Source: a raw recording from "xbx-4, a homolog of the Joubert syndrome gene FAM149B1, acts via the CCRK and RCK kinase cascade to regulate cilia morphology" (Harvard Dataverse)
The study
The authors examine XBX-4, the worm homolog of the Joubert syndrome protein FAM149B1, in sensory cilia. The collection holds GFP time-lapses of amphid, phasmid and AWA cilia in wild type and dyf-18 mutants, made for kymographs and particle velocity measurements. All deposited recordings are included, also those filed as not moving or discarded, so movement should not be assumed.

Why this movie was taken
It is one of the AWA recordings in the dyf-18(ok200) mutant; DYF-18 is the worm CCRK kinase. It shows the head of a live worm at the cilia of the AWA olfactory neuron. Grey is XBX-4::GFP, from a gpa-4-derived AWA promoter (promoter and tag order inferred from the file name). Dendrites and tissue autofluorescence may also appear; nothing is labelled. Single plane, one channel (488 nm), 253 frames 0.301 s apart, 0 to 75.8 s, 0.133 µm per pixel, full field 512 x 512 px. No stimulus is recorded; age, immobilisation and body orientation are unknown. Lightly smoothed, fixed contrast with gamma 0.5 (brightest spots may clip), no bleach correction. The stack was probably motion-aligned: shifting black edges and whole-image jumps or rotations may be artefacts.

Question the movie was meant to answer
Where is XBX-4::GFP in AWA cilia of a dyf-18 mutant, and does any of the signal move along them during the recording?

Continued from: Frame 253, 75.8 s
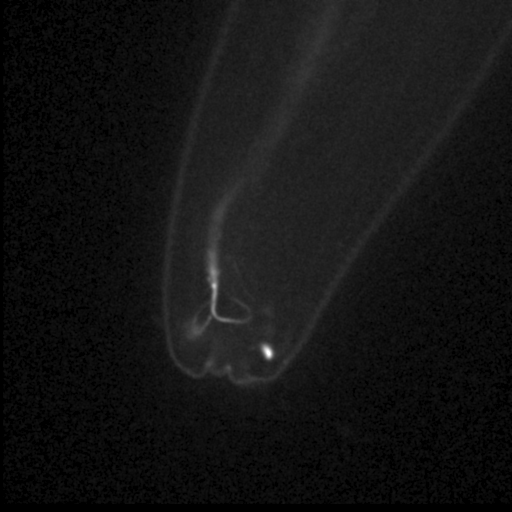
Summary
AWA's dendrite ends in an odour-sensing cilium at the nose, where IFT motors normally carry cargo along ciliary microtubules. XBX-4::GFP is weak in the dendrite, strongest in the probable ciliary base, and continues into the shaft and recurved processes. Two basal peaks about 1.7 µm apart are present from 0.0 s and keep their places. The distal, compact one is masked at 44.5 s as the view changes and stands out again by 49 s.

Beyond the base XBX-4 moves. Successive peaks leave the start of the shaft, creep along it at about 0.1–0.2 µm/s, cross the loop's first limb at 0.2–0.4 µm/s and mostly run up its returning limb at 0.2–0.6 µm/s. Two fainter streaks run back, at about 27–31 s (0.7 µm/s) and 37.5–41 s (1.1 µm/s).

The head also flexes slightly by 3.6 s, again from 26.5 s and from 50 s, and relaxes each time. The nose swings toward this AWA's side while the lip there draws back, which fits weak muscle contraction on that side and elastic recoil. Alignment held the nose still, so the rear of the head appears to swing instead. The cilium deforms passively. A plane change at 43–47 s hides and reveals its limbs. The base ends dimmer than it began, probably through defocus and bleaching, although some loss of protein cannot be excluded.

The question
The movie answers it. Location: XBX-4 is concentrated in the probable dendritic ending and ciliary base and also enters the shaft, loop and recurved process. Without a base or transition-zone marker, the exact compartments remain provisional.

Movement: yes. At least six outward tracks can be followed for several micrometres. One goes from the shaft at about 10 s through the loop to the end of its returning limb by 62 s. The recurved process carries outward peaks at 0–8 s and about 40–57 s. Dendrite and basal segment show none. Anterograde IFT is the likely cause, but no motor or IFT protein is labelled. The speeds are low compared with typical IFT, though in other worm cilia kinesin-II also moves at 0.1–0.35 µm/s across the transition zone (PMC11043347). Another dyf-18 recording of this set shows similarly slow outward tracks. The two wild-type recordings examined gave no clear tracks, but more branching, weaker or shorter signal and focus changes make them a poor test, so the effect of losing DYF-18 remains open.

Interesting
1. XBX-4 peaks speed up along the cilium, from about 0.1 µm/s on the shaft to 0.5–0.6 µm/s on the distal limb, clearest from 8 to 43 s and from 61 to 73 s. Slow release through a crowded proximal region, or a change of motor, could explain it. I am confident of the pattern, not of its cause. Two-colour imaging with kinesin-II, OSM-3 or an IFT protein, in wild type and mutant, would test it.

2. A compact XBX-4 peak persists where the broad base meets the narrow shaft, and moving peaks emerge just beyond it. It could be a pool near the transition zone that loads outgoing trains. I am confident that it persists, but not of its identity. A transition-zone marker would locate it, and photobleaching would test exchange.

3. Short projections surround the base and move with it, clearest at 0.0 and 11.4 s. Similar branches of the periciliary membrane grow from AWA's ciliary base when IFT is blocked for long (PMC11593760), so slowed transport could contribute here. I am moderately confident that they are fixed structures, but their origin is speculative. A membrane marker and wild-type comparison would help.

